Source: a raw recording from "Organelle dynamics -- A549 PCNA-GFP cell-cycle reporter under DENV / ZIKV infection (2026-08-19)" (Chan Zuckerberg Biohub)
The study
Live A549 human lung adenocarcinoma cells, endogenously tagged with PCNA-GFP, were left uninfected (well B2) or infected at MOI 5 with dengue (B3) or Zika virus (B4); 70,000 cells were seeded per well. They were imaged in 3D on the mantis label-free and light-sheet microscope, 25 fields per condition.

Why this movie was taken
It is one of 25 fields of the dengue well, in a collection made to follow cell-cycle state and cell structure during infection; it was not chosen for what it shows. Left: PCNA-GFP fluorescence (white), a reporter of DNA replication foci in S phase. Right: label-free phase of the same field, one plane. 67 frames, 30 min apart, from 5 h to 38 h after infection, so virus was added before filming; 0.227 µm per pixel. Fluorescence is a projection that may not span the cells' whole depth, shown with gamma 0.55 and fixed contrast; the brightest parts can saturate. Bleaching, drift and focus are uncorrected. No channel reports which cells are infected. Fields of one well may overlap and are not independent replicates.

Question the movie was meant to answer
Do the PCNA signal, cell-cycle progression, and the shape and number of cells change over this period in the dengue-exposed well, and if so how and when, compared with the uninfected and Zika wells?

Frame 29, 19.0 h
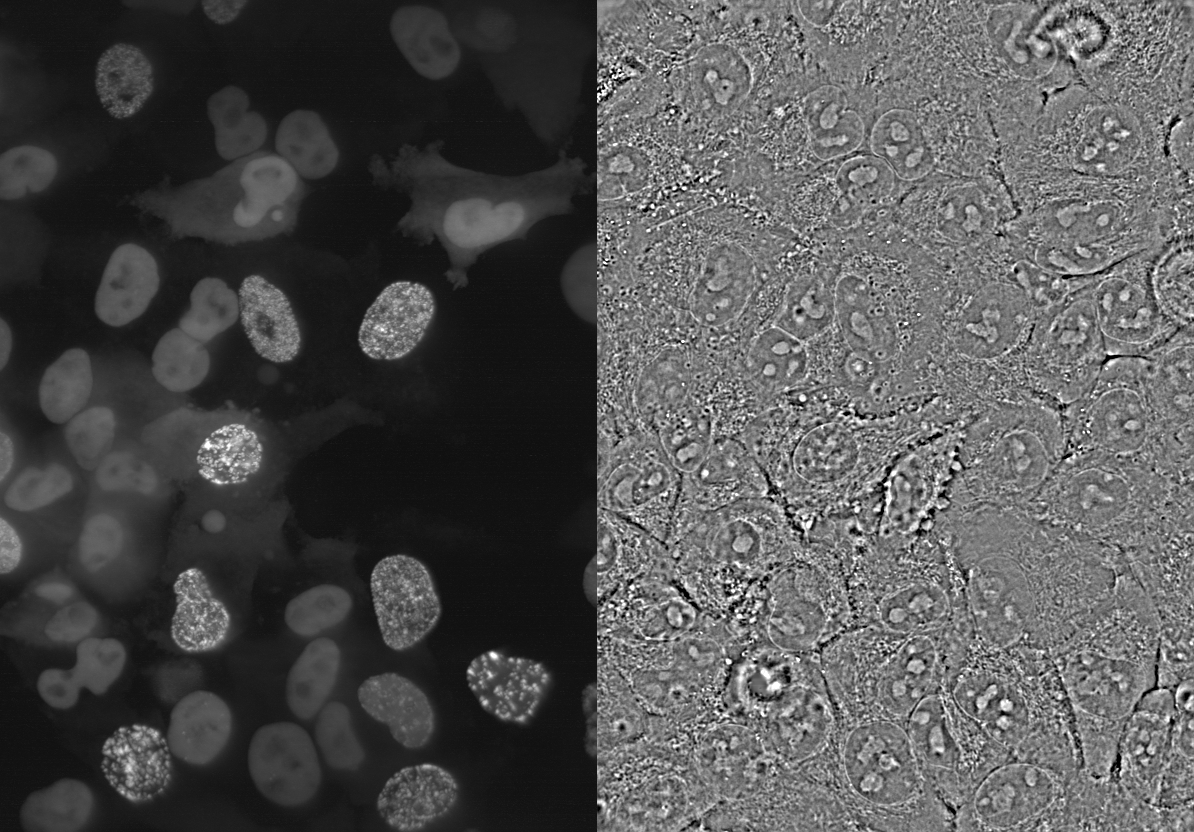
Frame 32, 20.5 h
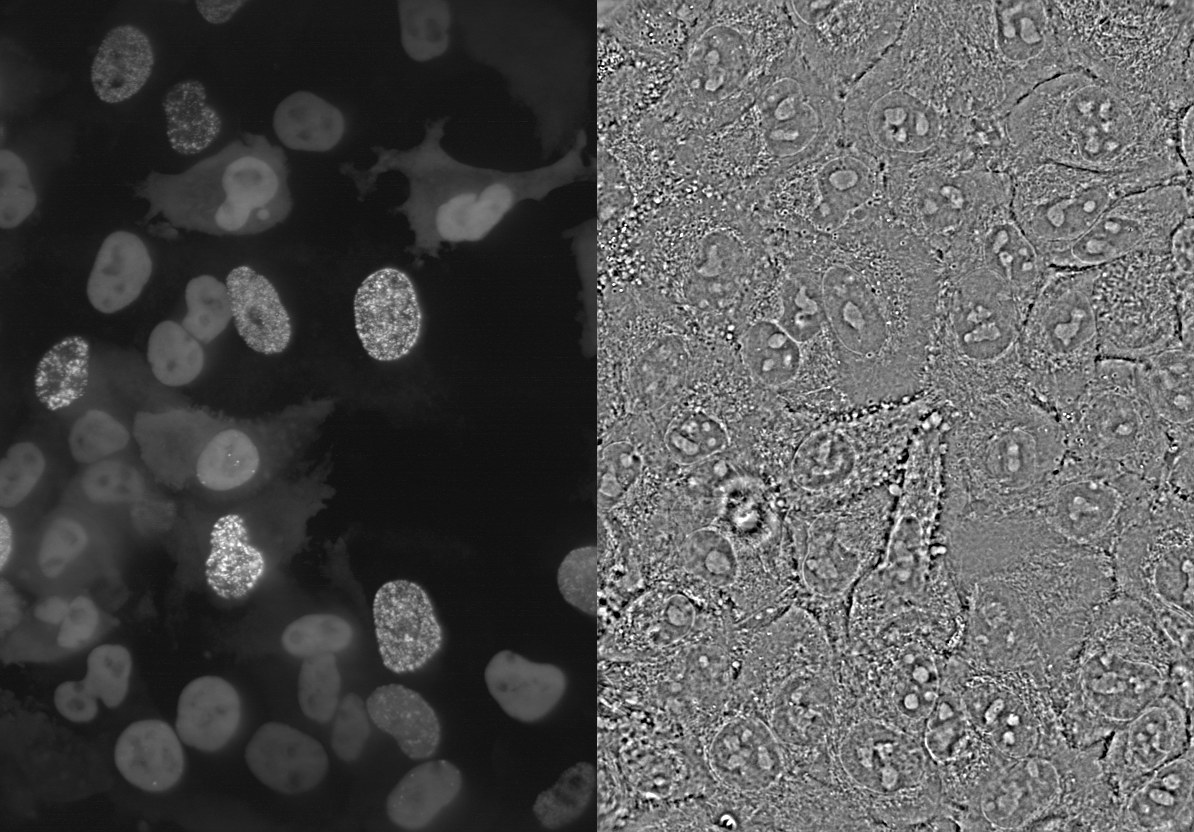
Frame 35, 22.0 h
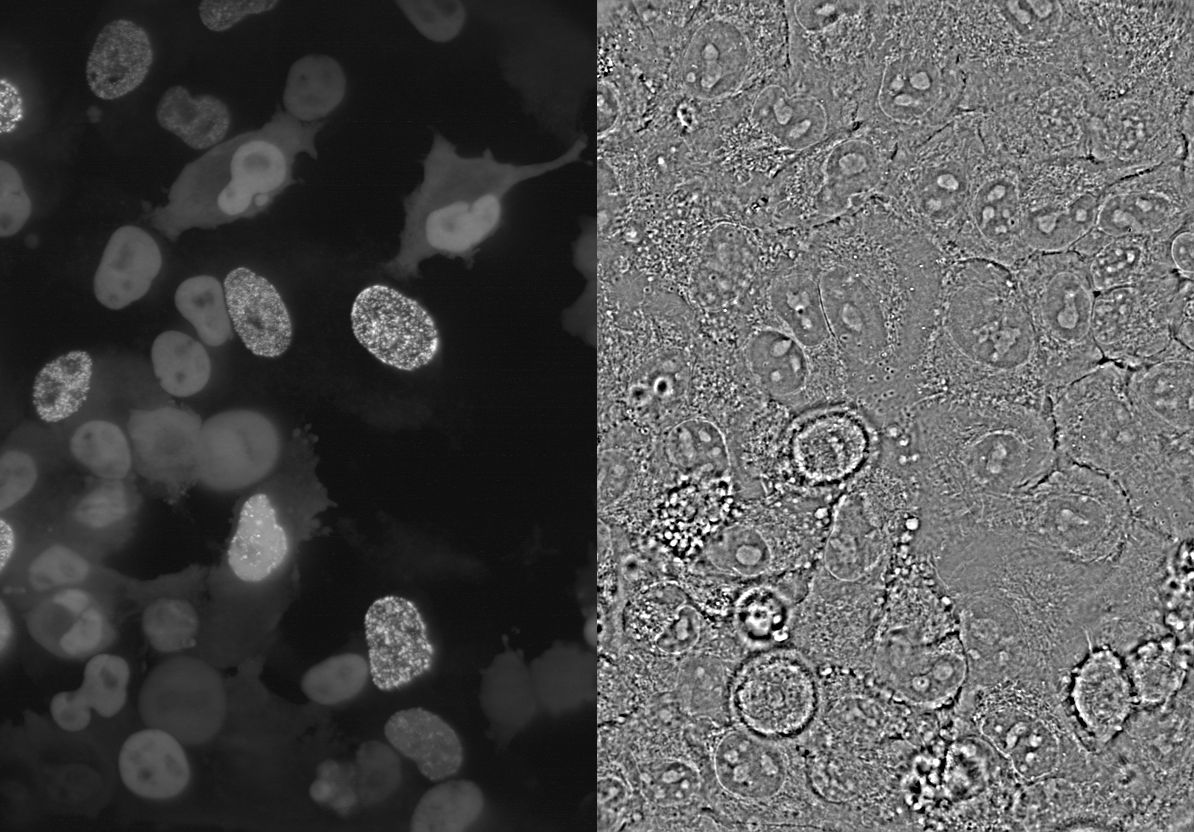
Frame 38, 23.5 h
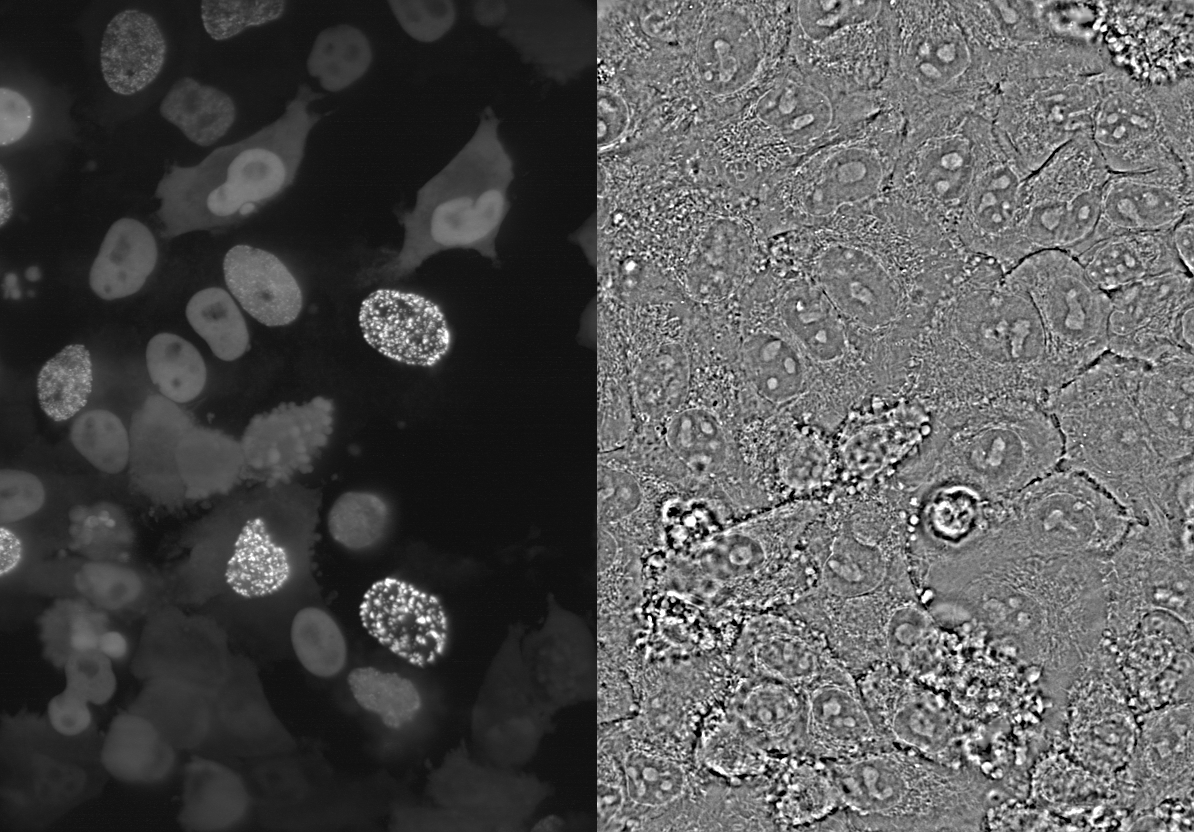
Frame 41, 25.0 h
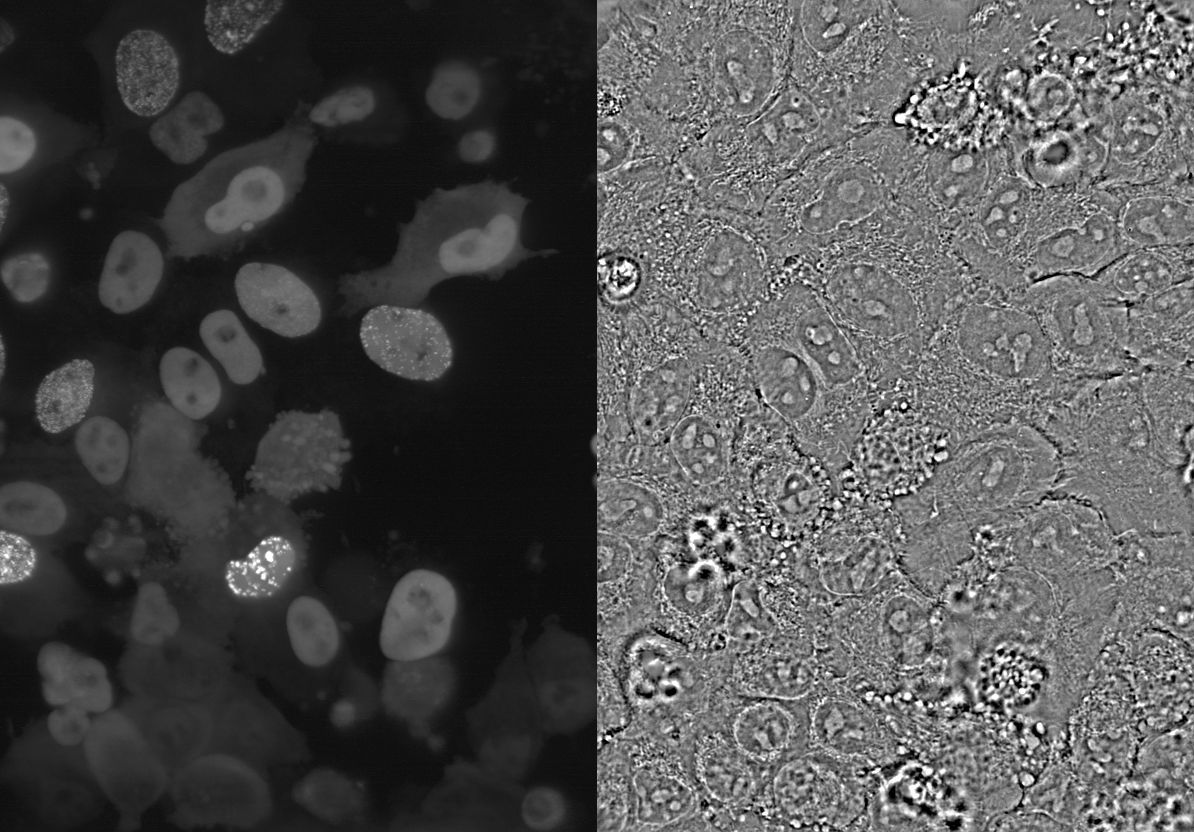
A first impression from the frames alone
An S-phase nucleus sheds most PCNA foci for about 1-2 h, then reloads them and finishes a coarse late-S pattern. Seen: dense foci at 20.5-21.0 h give way to bright, nearly smooth PCNA with a few spots at 21.5-22.5 h. The nucleus refills with coarse foci by 23.5 h, forms large clusters at 24.5-25.0 h and is smooth at 25.5 h. Diffuse signal rises as foci vanish, so PCNA is probably released rather than lost or out of focus. The shape also relaxes from pinched to teardrop during the lull, while the adjoining central cell rounds for mitosis. Known: a dip in PCNA foci between mid and late S has been described in HeLa. Inference: this may be a deep version of that dip, a reversible checkpoint or nucleotide pause, or replication responding to a mechanical change. The cell died around 32 h without visible mitosis.

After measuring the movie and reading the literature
Replication spots vanish for hours, then return
In a dengue-exposed culture, 2 of about 59 tracked cells that were copying their DNA lost most of the bright spots that mark copying for about two hours and then regained them; none of 34 tracked uninfected cells did, which is too few to say that infection is the cause.

What could not be tested comes first: whether DNA synthesis stopped (no EdU), whether foci hid outside the projected depth (no z-stacks here), and whether the cells were infected (no marker).

During S phase, PCNA on DNA gathers in foci that coarsen until replication ends. One nucleus in this dengue-exposed field broke that course. Its focus index rose from 0.040 to 0.101 by 20.0 h, collapsed to 0.027-0.040 at 21.5-23.0 h, returned to 0.100 at 23.5 h, formed large late-S clusters at 24-25 h, and fell for good at 25.5 h (0.014, then about 0.010). A few sharp foci persisted. Focus, exposure and saturation for the whole field do not explain it: other S-phase nuclei kept foci, and this nucleus had no saturated pixels in the lull.

A second nucleus, in B3_0134, went from 0.075 to 0.018 and back to 0.102 between 30.5 and 34 h. It is a different cell, intact at 38 h; the first fragmented near 32 h. The count is 2 of about 59 dengue-well tracks, 0 of 34 uninfected and 0 of 32 Zika; shallower dips occurred in one more dengue nucleus and one Zika nucleus. These counts do not show enrichment (exact chance about 0.40), and the main movie was chosen for its case; without it the count is 1 of 39.

It is not a universal step: a neighbour passed through late S without a gap and another stayed in S for 18 h. Shallow dips are common, however, uninfected tracks included, so an exaggerated normal dip remains possible.

That PCNA was released is favoured in the first cell, where inter-focal signal rose from 0.178 to 0.28. Against this, total signal had begun to rise before the collapse, projected total is not conserved at true S exit, and in the second cell inter-focal signal stayed in its earlier range. Pinching is a weak cause: the first nucleus was pinched with dense foci for about seven hours.

The best reading, about even odds, is a reversible replication pause. The nearest known result is hydroxyurea, which makes PCNA leave and return in the same cell (PMC11765805); what is left as new is a lull of about two hours with no drug. No account of it was found in ten searches, and the record has no paper. Next: inspect the z-stacks, count all 75 fields with the archive's tracks, pulse EdU in a lull, and stain afterwards for viral protein.

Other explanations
1. Ordinary mid-to-late S dip, exaggerated in a few cells: about 0.2; as a universal deep step, below 0.05. Against universal: the upper neighbour rises 0.062 to 0.135 and exits without a gap; the left nucleus stays in S from 20 to 38 h; 0 of 34 uninfected tracks. For an exaggerated form: shallow dips (0.6-0.8) are common, including in uninfected tracks, and the left nucleus itself sinks from 0.082 to 0.048 before rising to 0.147. Only 13 uninfected tracks cover mid-S to exit, so a frequency below about 20% there cannot be excluded.
2. Mechanical squeezing or movement: about 0.1. For: the deep cases are pinched or kidney-shaped, and the main cell moved fast just before. Against: the main nucleus was pinched with dense foci for about 7 h. Lobing was not compared with unaffected nuclei.
3. Projection depth, focus, compression or wrong cell: about 0.07. Against: continuous track, sharp residual foci, unaffected neighbours, two cells. Not excluded without z-stacks.
4. S exit followed by repair foci or re-replication: about 0.05. Against: residual foci never vanish and the main cell resumes a normal late-S series.
5. Light damage: a possible cause of the pause, not separable; it would act in all wells.
Remainder about 0.08: other or unknown.

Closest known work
Nearest: PMC11765805 (opened at passages). Hydroxyurea removes PCNA foci within minutes in HeLa, PC3 and DU145, and restoring nucleotides brings them back in the same cell. Same: reversible loss and return of foci, then completion of the cycle. Left as new: no drug was given, A549, and a lull of about 2 h in 2 cells.
PMC5464964 (opened at passages): endogenous mRuby-PCNA; granularity described as increasing to a maximum at the end of S. No mid-S gap in the passages read.
PMC3447815 (opened at passages): PCNA chromobody; low-dose hydroxyurea inhibits mid and late S foci. No spontaneous lull in the passages read.
PMC4725372 (opened at passages): bound/free PCNA ratio almost constant through early, mid and late S in HeLa.
The 'known dip in HeLa' was not located in ten searches of open papers; it may exist outside them.

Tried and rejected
Universal deep dip: rejected. Virus enrichment: not supported by the counts (2 of 59 against 0 of 34). B3_0069 frame 14 (0.09): the nucleus ended S and entered mitosis; the track jumped to another cell. Left nucleus of the main movie as an interrupted case: S is continuous, dimmer in the middle; its track before frame 33 is another nucleus. Upper-cell dip in main (0.60, frame 14): slow drift in early S. B3_0134 dips at 0.55 (frame 13) and 0.56 (frame 24): not viewed, not counted. First automatic scan used stricter linking and, before B3_0134 was opened, found only the main case. Detector control: 358 of 360 simulated lulls recovered, but these were inserted into finished tracks, so lulls that break a track would be missed. A check returned no output and was rewritten as a check. Segmentation cut the nucleus at frame 39 (area 2078), and the B3_0134 nucleus was cut by the panel edge in frames 47-52.

